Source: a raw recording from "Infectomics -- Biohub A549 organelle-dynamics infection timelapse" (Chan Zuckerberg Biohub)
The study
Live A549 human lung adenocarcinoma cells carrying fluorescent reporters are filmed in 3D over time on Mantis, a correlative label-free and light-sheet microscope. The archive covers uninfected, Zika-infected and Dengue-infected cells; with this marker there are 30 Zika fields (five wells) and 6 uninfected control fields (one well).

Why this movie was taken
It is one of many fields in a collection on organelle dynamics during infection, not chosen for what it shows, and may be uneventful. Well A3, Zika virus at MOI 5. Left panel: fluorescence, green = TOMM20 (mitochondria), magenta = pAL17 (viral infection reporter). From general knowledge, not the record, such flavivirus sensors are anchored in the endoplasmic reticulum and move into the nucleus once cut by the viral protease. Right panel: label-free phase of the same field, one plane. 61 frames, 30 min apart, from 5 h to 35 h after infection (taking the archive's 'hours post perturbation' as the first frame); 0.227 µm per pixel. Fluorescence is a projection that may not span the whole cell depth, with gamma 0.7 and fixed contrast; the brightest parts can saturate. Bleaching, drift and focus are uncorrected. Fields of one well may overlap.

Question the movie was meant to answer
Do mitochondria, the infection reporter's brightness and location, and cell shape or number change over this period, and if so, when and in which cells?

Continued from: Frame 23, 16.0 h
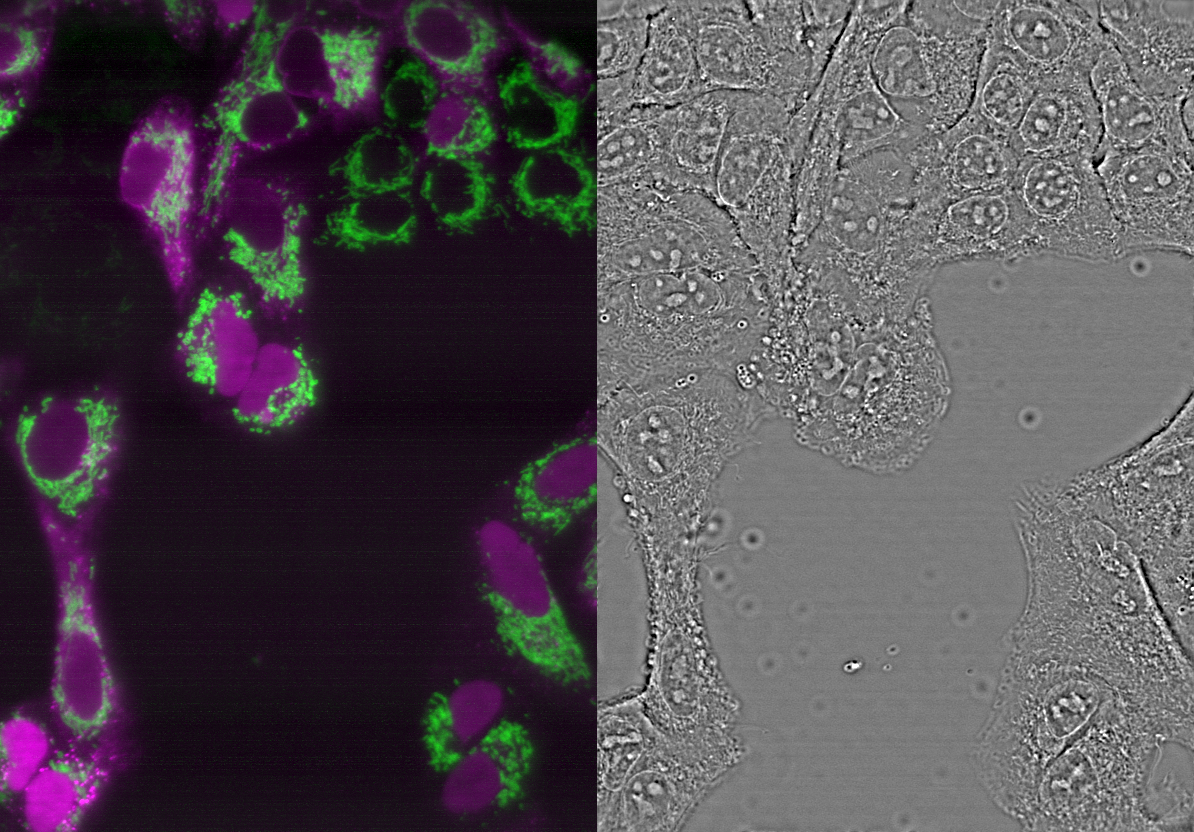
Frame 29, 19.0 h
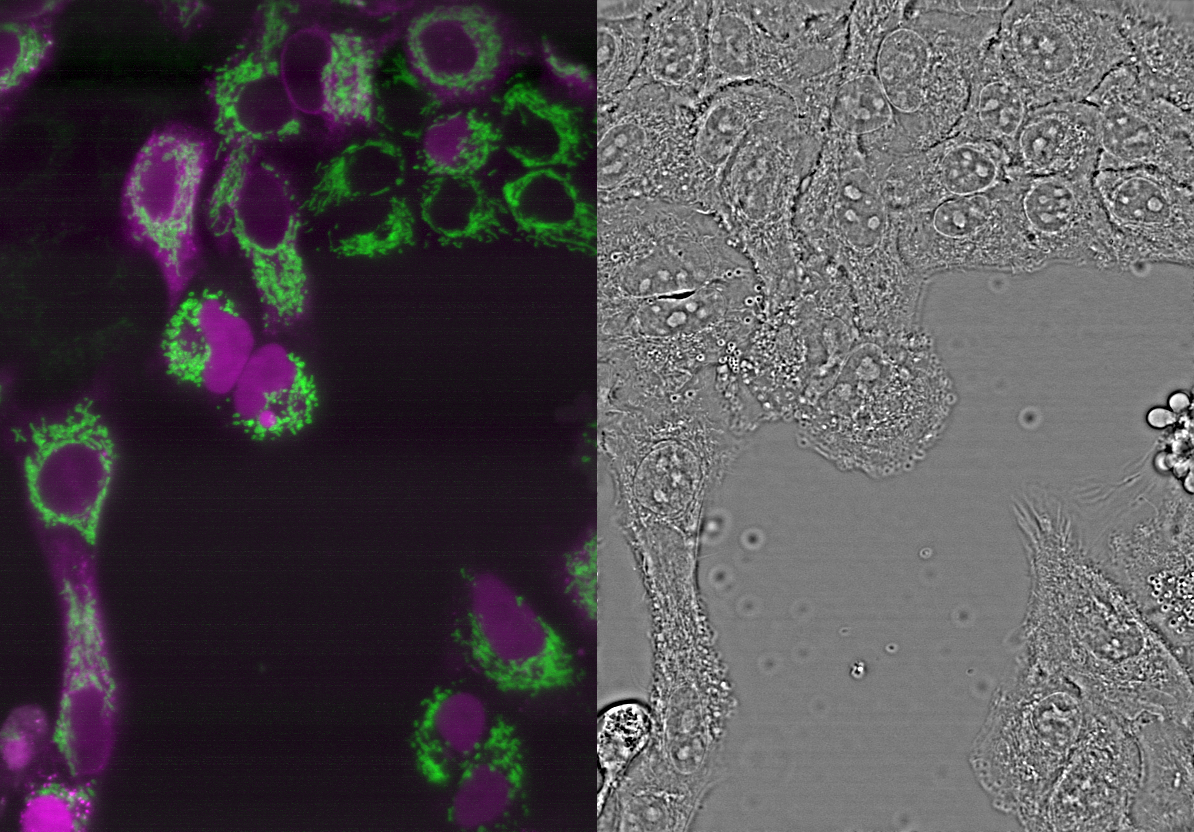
The first cell deaths appear, and both follow a shift of pAL17 into the nucleus. One of the two reporter-bright cells beside the bridging cell turns granular by 18.0 h and has rounded up by 18.5 h. By 19.0 h it is a compact, refractile body with much dimmer pAL17. Thickening should brighten the signal, so the loss probably reflects leakage or degradation of the reporter. Its neighbour stays flat and bright. Death some 5-6 h after the nuclear rise became visible fits infection-driven killing but does not prove it.

Across the gap, another cell collapses between 18.0 and 18.5 h into large, apoptosis-like blebs, leaving retraction fibres. Its nucleus was only moderately bright, but pAL17 had already become mostly nuclear, about three times the cytoplasmic level by 17.5 h. Total brightness, which depends on reporter expression, is therefore a poorer guide than location.

The free-edge pair keep short, rounded mitochondria, and their nuclei are indented, the upper one budded, around crowded cytoplasm. Their nuclear pAL17 has stayed high since 13 h while unshifted nuclei faded. Zika gathers ER into a large perinuclear replication compartment from about 16 h in HeLa cells (PMC10754076), a plausible cause of the dents. TOMM20-only cells keep threadlike networks.

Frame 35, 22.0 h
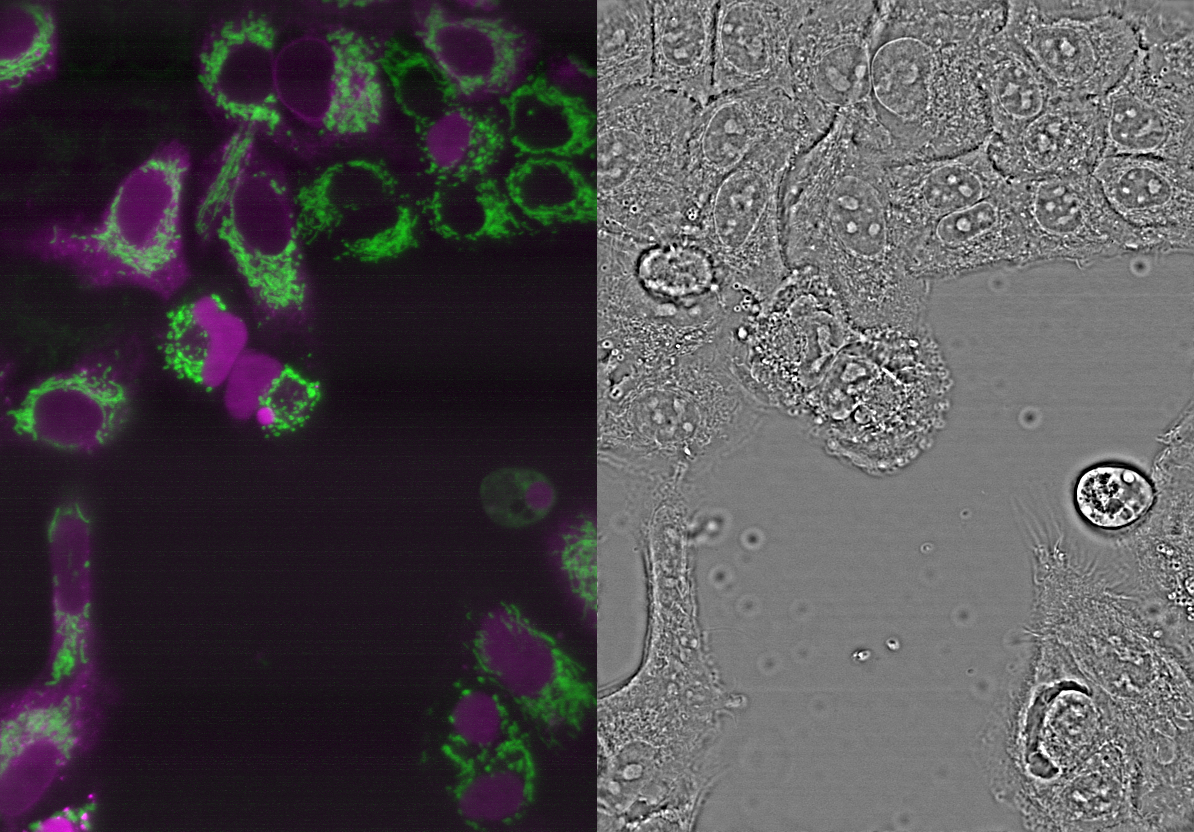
The free-edge pair now looks infected. Their mitochondria remain short and beaded, and in each cell they ring a rounded cytoplasmic zone, roughly 10 µm across, that dents the nucleus, probably a viral replication compartment; Zika compartments in HeLa cells reach a similar size (PMC10754076). In the lower cell a pAL17 focus beside this zone becomes more compact and intense, perhaps aggregated sensor or remodelled ER. Nuclear pAL17 stays high and even, and both cells become coarsely granular.

Division continues alongside: the cell above the bridging cell rounds by 19.5 h, its pAL17 redistributing, and forms two daughters by 20.0 h. One flattens with threadlike mitochondria; the other stretches along the bridge. This parent had not shifted its reporter into the nucleus.

The blebbed cell becomes a smooth, vacuolated body with diffuse TOMM20 and a small, condensed pAL17 remnant, supporting death. A nearly reporter-dark sheet cell blebs from about 20.5 h and rounds, lasting longer than the mitoses here, so it is probably dying. From about 20 h a crescent-shaped cleft opens around one nucleus of the two-nucleus cell; vacuolation or one cell engulfing another are possible.

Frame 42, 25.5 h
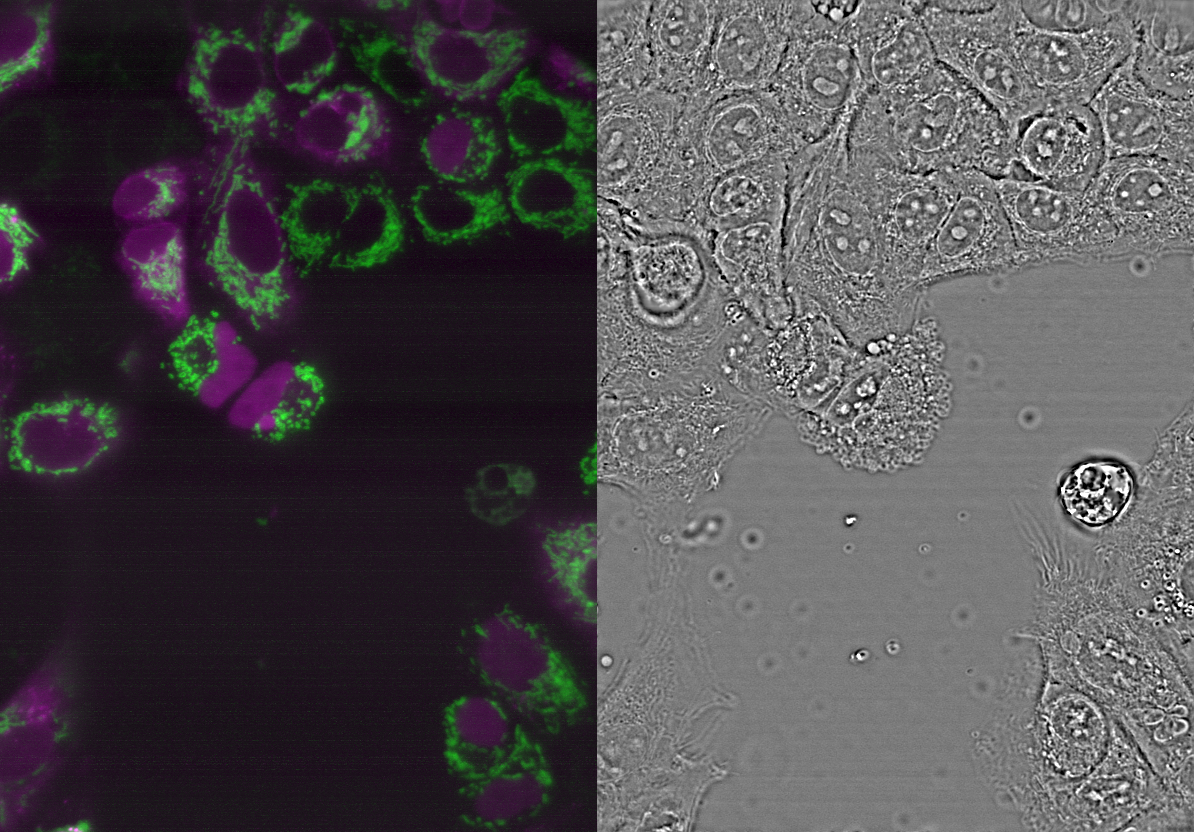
Cells with the reporter still divide late in the experiment, but only where it has not shifted into the nucleus. The spread cell above the free-edge pair rounds between 23.0 and 24.0 h, when pAL17 and TOMM20 intermix throughout its body, and has two daughters by 24.5 h. pAL17 refills their nuclei by 25.0 h, so this is post-mitotic re-entry, not evidence of cleavage. A large-nucleus sheet cell also divides, around 24.0 h.

The free-edge pair survive with short mitochondria and dented nuclei. In the lower cell, the pAL17 focus dims from about 23 h but remains as a rounded spot, and the mitochondria spread into a crescent around the same crowded zone. The proposed replication compartment therefore persists, and the focus is probably a separate pool, such as aggregated sensor. The upper cell keeps its ring and its budded nucleus.

The stretched daughter draws its nucleus and mitochondria out of the bridge, leaving a thin remnant. The cleft across the gap closes around an intact nucleus, arguing against lethal engulfment, while a similar one appears around the small sheet cell whose pAL17 is mostly nuclear. The rounded sheet cell never divides, supporting arrest or death.

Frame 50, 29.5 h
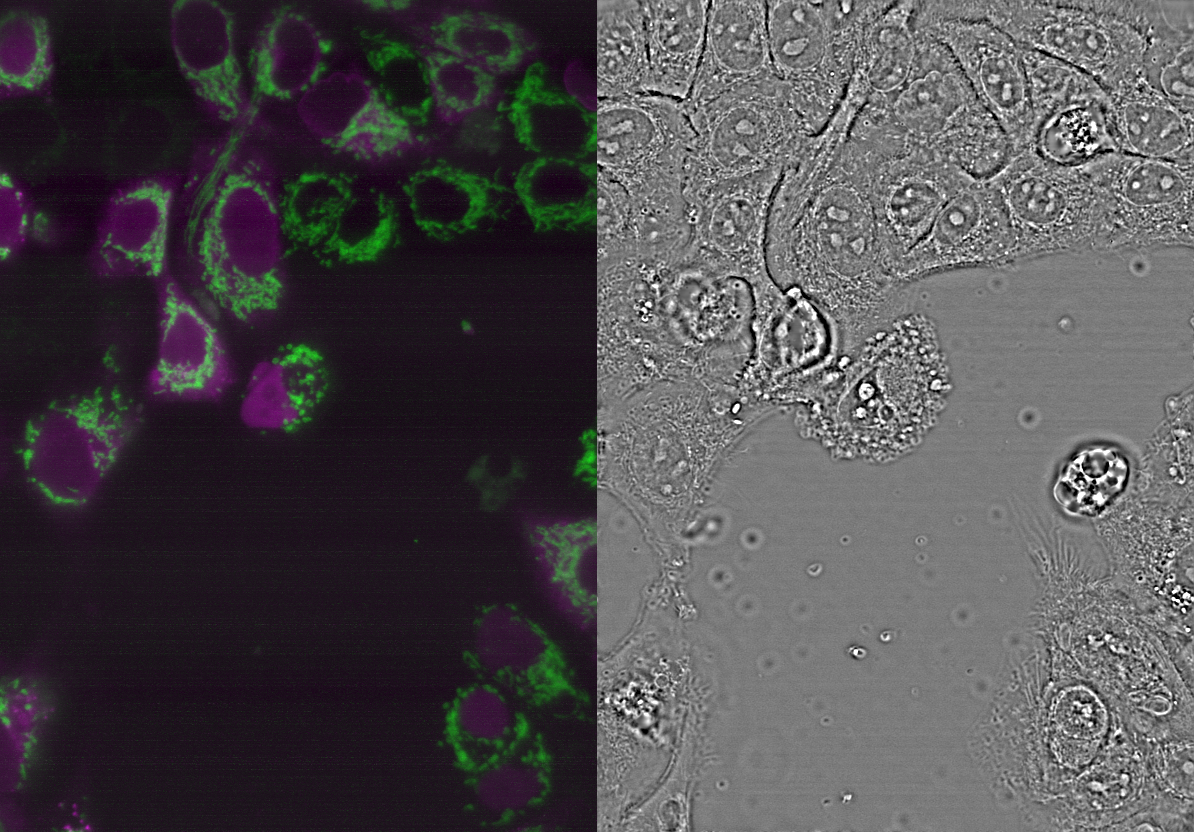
The upper free-edge cell dies, giving the clearest link so far between the suspected infection phenotype and death. Its budded nucleus becomes more deeply lobed by 26.0-27.0 h while still holding pAL17. By 28.0 h the cell is a cluster of refractile blebs, with nuclear pAL17 broken into small pieces and its mitochondrial ring nearly gone, resembling apoptosis. By 29.0 h its signals have vanished and a daughter of the 24 h division occupies that place, still with threadlike mitochondria. The lower free-edge cell remains attached but contracts slightly and grows bright vacuoles, its mitochondria still short.

The sheet cell with the crescent cleft also blebs apart by 26.0 h and loses most nuclear pAL17, so there the cleft preceded death; vacuolation or engulfment both remain possible. Its reporter had been mostly nuclear for hours, so both deaths follow the same shift. A reporter-positive neighbour without the shift rounds by 27.0 h and two flat cells follow, most likely daughters. Thus proliferation continues beside death.

A new rise may be starting in the spread cell behind the free edge, a daughter of the 9.5 h division. Its nuclear pAL17 gains about 40% between 26.5 and 29.5 h as other nuclei fade.

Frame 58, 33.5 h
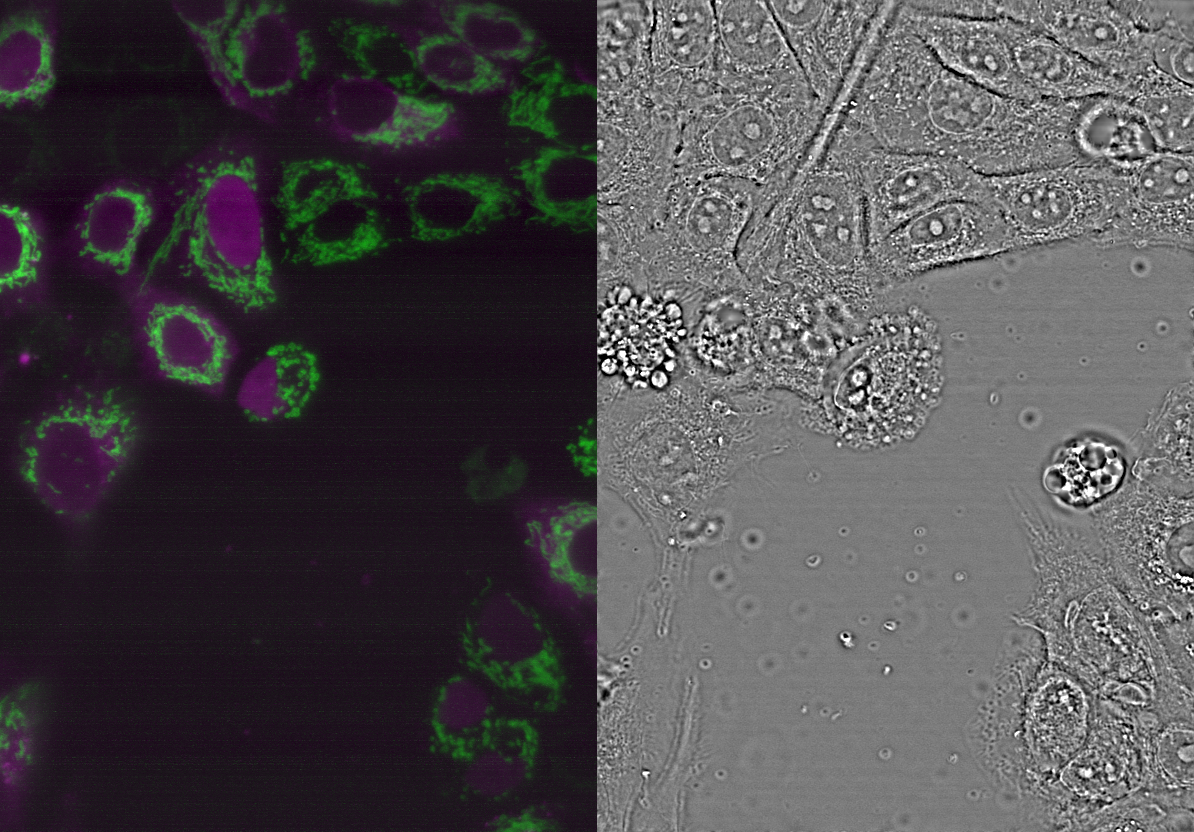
Death and repair continue side by side, now with a second, late protease signal. A granular, nearly reporter-dark cell behind the free edge bursts into apoptosis-like blebs between 32.0 and 33.0 h, with only tiny pAL17 specks nearby. The reporter therefore cannot tell us whether it was infected.

In the spread cell behind the free edge, nuclear pAL17 doubles between 29.5 and 33.5 h, and its nuclear-to-cytoplasmic ratio climbs from about 1 to above 2.5. Its nucleus narrows a little, but too little to explain a doubling, and thickening would not lower the cytoplasmic share. Sensor cleavage is therefore likely, as in the cells that shifted before 16 h, although its mitochondria remain threadlike. By contrast, the daughter that filled the dead cell's place flattens, ringing its nucleus with mitochondrial threads as its pAL17 dims, which fits thinning.

The lower free-edge cell stays alive, still vacuolated, with short mitochondria and a nucleus flattened against its crowded cytoplasm, so this phenotype can last many hours without killing. Beside the spread cell, the long thin process of a sheet cell straightens, probably under tension, and its mitochondrial bundle shortens to a segment at the lower end.

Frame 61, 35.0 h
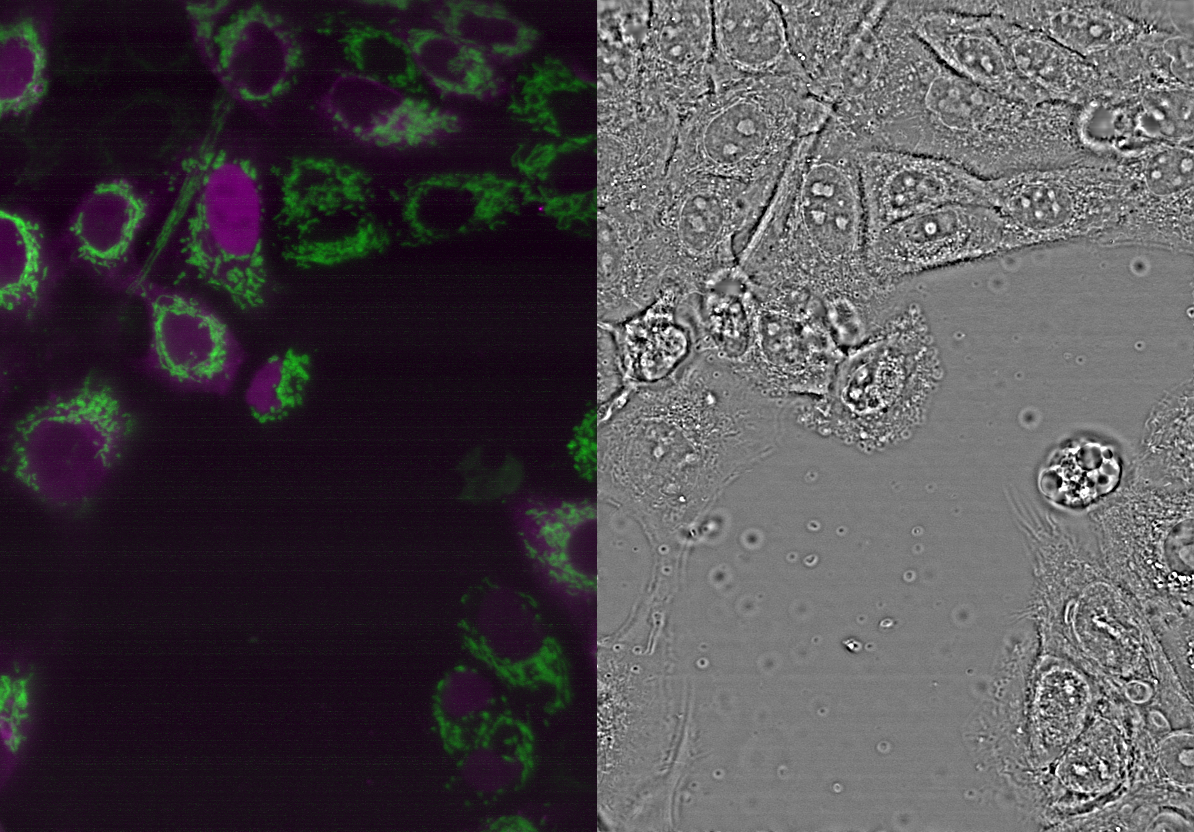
The blebbing cell behind the free edge moves into a later stage of death. Its blebs are gone by 34.0 h, leaving a compact granular body, which by 34.5 h is an angular, vacuolated remnant still tethered to its neighbours.

The lower free-edge cell now condenses too: its nuclear pAL17 occupies less area and its short mitochondria crowd into a tight crescent. It still has an attached lamella, so this may be early failure rather than death.

In the spread cell behind the free edge, nuclear pAL17 keeps rising, by about a fifth from 33.5 to 34.5 h and further at 35.0 h, while most other nuclei stay dim. Continuing cleavage and import fit this better than retention of an old pool. Its mitochondria remain largely a network, so the reporter shift can precede visible fragmentation. The bundle in the neighbouring thin process re-extends by 35.0 h as the process bends and thins, so its earlier shortening was reversible, or part of it had lain outside the projected depth.

No new division is evident. By the end, mostly nuclear pAL17 persists in the lower free-edge cell, the spread cell and the two-nucleus cell across the gap, while the other reporter-positive cells keep threadlike mitochondria and weaker nuclear signal.

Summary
A549 cells crawl, divide and reposition mitochondria along their cytoskeleton. Zika remodels the ER, and its protease should free pAL17 to enter the nucleus. From 5 to 12.5 h the sheet mainly proliferates: divisions appear at 6.5, 9.5 and 11 h, and daughters rebuild TOMM20 networks quickly. An outlying cell contracts at 8 h, recovers, then bridges the gap and hauls its nucleus across by 16 h. From about 11.5 to 16 h, pAL17 becomes mostly nuclear in roughly eight cells, most brightly in two adjacent cells, probably through cleavage. One of these bright cells and another shifted cell across the gap die at 18-19 h. The free-edge pair, also shifted, develops short mitochondria around nucleus-denting cytoplasm from about 14.5-16 h. A shifted sheet cell dies by 26 h and the upper free-edge cell by 28-29 h; the lower survives to 35 h, condensed. From about 27 h a further cell shifts, its nuclear pAL17 rising three- to fourfold by 35 h. Two nearly reporter-dark cells also bleb, around 20.5 and 32-33 h. Divisions continue to about 27 h, and most other cells keep threadlike mitochondria.

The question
Largely yes. Nuclear pAL17 rises outright in the two bright cells (12.5-15.5 h) and the late cell (27-35 h). In the other shifted cells nuclear signal holds or rises modestly while cytoplasmic signal drains, raising the nuclear-to-cytoplasmic ratio from about 0.5-0.9 at 9.5 h to 1.5-5 by 16 h. Unshifted cells stay near 0.6-0.8 as all signals fade. Uninfected fields fade too, but 65 of 66 sampled nuclei stayed below 1, so fading alone does not produce the shift. Mitochondria shorten persistently in the free-edge pair, whereas TOMM20-only cells keep networks and the late cell is still largely networked at 35 h. Shape changes with migration, mitosis and death; about ten divisions and six deaths are visible, one death only probable, though migration prevents a net count. Uneven reporter expression, projection, hand-picked control nuclei and the lack of viral staining leave infection unproven.

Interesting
1. The reporter's location, not its brightness, separates fates: all four reporter-positive cells seen to die had become mostly nuclear first, and no shifted cell divided, while unshifted cells did at 20, 24 and 27 h. Infection may arrest and kill these cells, or arrested cells may accumulate sensor. The association is clear in this field but rests on few cells; the cause is uncertain. Test: score ratio, division and death in all fields, with a cleavage-dead sensor and a protease inhibitor.

2. The free-edge cells share mitochondrial rings and dented nuclei but meet different fates. This could be a replication compartment with varying tolerance, or general stress; Zika gathers ER beside the nucleus from about 16 h in HeLa cells (PMC10754076). The phenotype is clear; a viral origin is likely but unproven. Test: fix and stain for dsRNA, NS3 and ER, with a live caspase reporter.

3. In the bridging cell (11.5-16 h), the nucleus moves after the tip anchors, and mitochondria sort to its poles. Actomyosin pulling is probable, and crowding may displace mitochondria. The sequence is clear, the mechanism a guess. Test: inhibit myosin II or sever the anchorage by laser, imaging lamin and microtubules.

